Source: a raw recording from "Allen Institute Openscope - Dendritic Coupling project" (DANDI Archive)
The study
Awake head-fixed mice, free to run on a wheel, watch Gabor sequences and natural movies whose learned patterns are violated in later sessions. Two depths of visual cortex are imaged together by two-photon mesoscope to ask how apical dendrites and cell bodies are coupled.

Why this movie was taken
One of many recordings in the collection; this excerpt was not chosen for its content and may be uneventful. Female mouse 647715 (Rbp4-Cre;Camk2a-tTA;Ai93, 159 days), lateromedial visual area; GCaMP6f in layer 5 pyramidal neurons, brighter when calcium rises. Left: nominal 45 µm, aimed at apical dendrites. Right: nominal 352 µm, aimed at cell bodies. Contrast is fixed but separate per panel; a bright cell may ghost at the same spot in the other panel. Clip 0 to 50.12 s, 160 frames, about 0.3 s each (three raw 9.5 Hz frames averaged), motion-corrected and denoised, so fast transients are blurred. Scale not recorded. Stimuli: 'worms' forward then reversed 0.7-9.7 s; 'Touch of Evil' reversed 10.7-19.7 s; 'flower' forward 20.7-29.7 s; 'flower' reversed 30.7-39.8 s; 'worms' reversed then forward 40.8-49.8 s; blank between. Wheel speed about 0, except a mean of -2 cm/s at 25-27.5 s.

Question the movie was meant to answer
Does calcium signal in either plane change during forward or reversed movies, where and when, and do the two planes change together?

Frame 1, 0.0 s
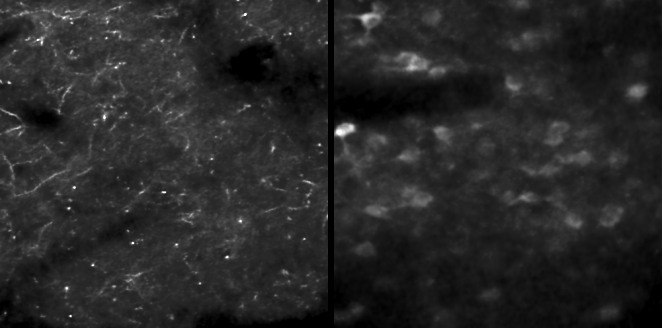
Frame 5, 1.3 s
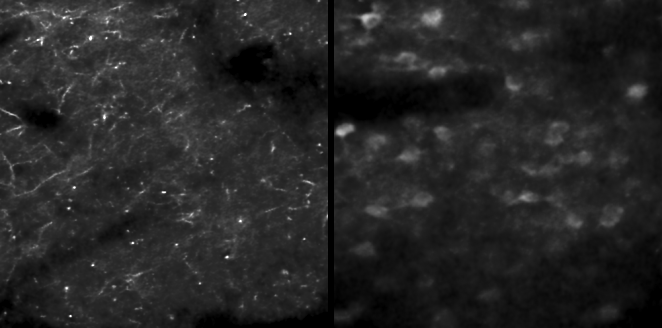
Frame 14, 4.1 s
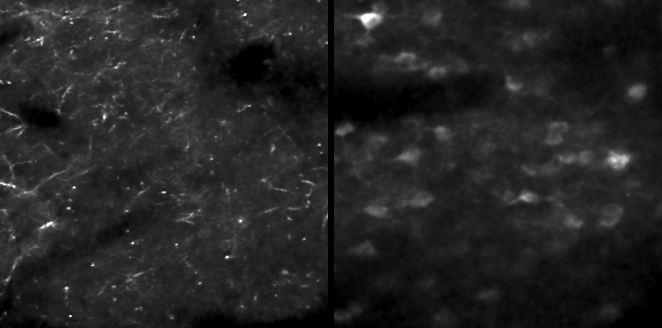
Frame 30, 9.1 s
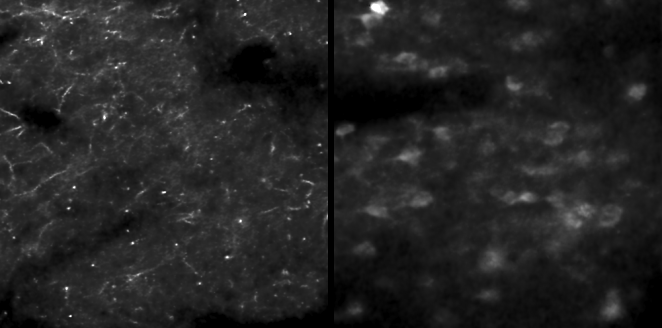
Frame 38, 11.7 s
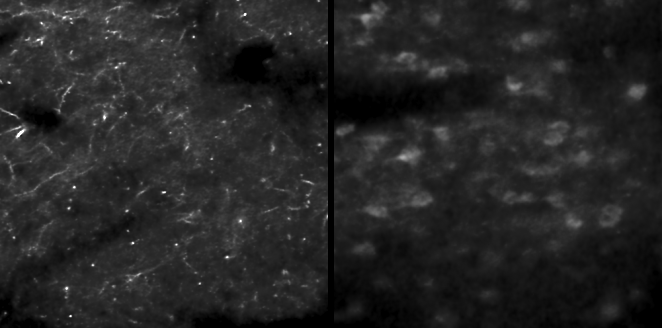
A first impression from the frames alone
Four spindle-cell bursts form a near-palindrome around the presumed reversal of 'worms'. The noted peaks are 3.2, 5.0, 6.3 and 8.2 s. Outer and inner pairs share almost the same midpoint (5.70 and 5.65 s). If the 0.7-9.7 s block switches direction halfway, near 5.2 s, both pairs fit one response lag of about 0.45-0.5 s, plausible for visual delay plus GCaMP6f rise and frame averaging. Inference: two image features may each drive the cell once in each direction, so the apparent irregular rhythm is a stimulus readout. Caution: the switch time is assumed, four peaks can look symmetric by chance, and the last block fits less well: its peaks at 42.5 and 48.2 s miss the predicted times by about half a second, and two predicted bursts are weak or absent.

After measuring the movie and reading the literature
One neuron prefers one film; mirror timing unproven
One deep visual-cortex cell in one mouse was most active in all four showings of one film clip ('worms') across two recording days, but the mirror-like spacing of its four flares was seen in one showing, could be chance, and failed the tests available here.

The test that would settle this, aligning the raw trace to movie image over all 'worms' presentations, cannot be run here: the switch frame is not in the record. What can be tested mostly fails to support the mirror.

The four bursts are real. One deep soma rises at 3.15, 5.04, 6.30 and 8.19 s, each 20-51 times trace noise, without motion or a matching step in the shallow plane.

The firmest finding is which film accompanies its activity. In 4 of 4 'worms' blocks over two days its mean exceeded every other movie block of that session (6 of 6 lower). It is the only one of 57 matched cells to do so on both days, and ranks first of 57 on each, while five neighbours show the opposite. About 0.7 cells would pass both days by chance and this cell was chosen for its first-day bursts, so the independent evidence is its second-day rank. There the 'worms' blocks are adjacent. It was near silent in a Gabor session. This makes a film-related response likely; the feature responsible is untested. Timing repeats weakly: like-for-like first halves correlate 0.61 (reversed) and 0.41 (forward), mismatched ones 0.07 and 0.35, single trials.

The palindrome rests on one cell in one block. Four random bursts pair this well 30% of the time, 9% near the required place. Other cells mirror as well in 22% of one-way blocks and 24% of turned-round ones. Ten mixed blocks show no more population mirroring than ten pure ones, though an injected mirror in a quarter of cells would have shown. In this cell the reverse-first block is also nearly symmetric, but with a lag of 0.1-0.25 s rather than 0.5 s, and the second half does not match fully reversed 'worms' from three days earlier (r -0.39). One-frame timing and changing gain leave the idea possible.

Processing: averaging three raw frames and denoising blurs each peak to about 0.3 s, enough to make midpoints look equal or lags unequal; denoising could also smooth weak bursts away. Neither would plausibly create four large bursts in one soma. The 50 s excerpt gives one trial per condition, which by itself can produce an apparent palindrome.

Many response moments per film (PMC10619982) and gain-variable episodes (PMC8397750) are known in visual cortex. What remains is one layer 5 example, with mirrored readout a lead at about one in five.

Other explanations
(1) True image readout, one burst per feature per direction (~20%). For: shared midpoint 0.47 s after mid-block; the reverse-first block also mirrors (r 0.85). Against: implied lags differ, ~0.5 s versus ~0.1-0.25 s, a gap of about one frame; if the film turns at its middle, the second half should match the second half of fully reversed 'worms' three days earlier, but that was silent (r -0.39). Single trials. (2) Chance: four random bursts share midpoints within 0.16 s in 30%, and near the required place in 9%; simulated bursts reach mirror r>=0.74 in 11% (four) and r>=0.85 in 13% (two); real cells reach r>=0.74 in 24% of mixed (N=158) and 22% of pure (N=169) cell-blocks. (3) Second half reversed in place (images 9 to 4.5 s): predicts no mirror; predicted shared segments fit poorly; unsettled because the record lacks the switch rule. (4) Running or arousal: wheel ~0 (caption), but pupil and eye position unavailable. (5) Motion or plane crosstalk: motion rejected. At the four burst frames the shallow panel at the same spot changes by only -2.3 to +2.4 units while the soma rises 92-139, so the bursts did not come from above; a shallow event at frame 94 coincides with a 26-unit soma rise, another at frame 122 does not.

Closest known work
Nearest: PMC10619982 (opened, passages read): visual neurons have >5 'movie-fields' each, 97% of thalamo-cortical neurons are tuned, and visual-cortical selectivity survives scrambled frame order. Same: several response moments per cell in a film. Differs: spikes, scrambling not reversal. PMC8397750 (opened, passages read): V1 episodes precise in movie time with gain varying across weeks; differs by many repeats, V1, no reversal seen. PMC10860604 (opened): pattern violations in soma and dendrites, Gabors and moving squares. PMC6974354 (abstract only): layer 5 soma-tuft coupling. Left as new: only one layer 5 LM example across forward and reversed playback; no principle. No paper on forward-reverse turnarounds in single cells was found, a limited search.

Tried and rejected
First population mirror test (circular-shift null) scattered in both directions: reverse-first 'worms' z 2.0 (deep) and 3.0 (shallow) near the axis, forward-first 'worms' -2.0 and -3.2, flower controls down to -6.1. It confounds shared modulation, so it was replaced by a same-cell versus other-cell null: mixed blocks mean z 0.30 (deep), 0.78 (shallow); pure 0.92 and 1.46, some bias from autocorrelation. Favouring a mirror: forward-first 'worms' alone gives 1.5 (deep) and 2.3 (shallow), but pure blocks reach 3.3. Injection control, deep plane, axis at 0.47 s lag: a mirror in 25% of cells raises mean z from ~0.3 to 1.5-2.0, in all cells to 5-7; so a widespread mirror at that lag would be seen, a single-cell one would not. Cross-session controls: forward first halves z 2.6 ('worms'), 3.4 (flower), reversed flower 2.1; but reversed 'worms' first half only 0.8, and a mismatched control reached 1.5. Repeat control z 5.0 against 1.3-1.4. My earlier reading of a soma ghost in the shallow panel is withdrawn: slow correlation only (focal r 0.78, shifted-trace maxima 0.69-0.80) with no burst-locked steps.

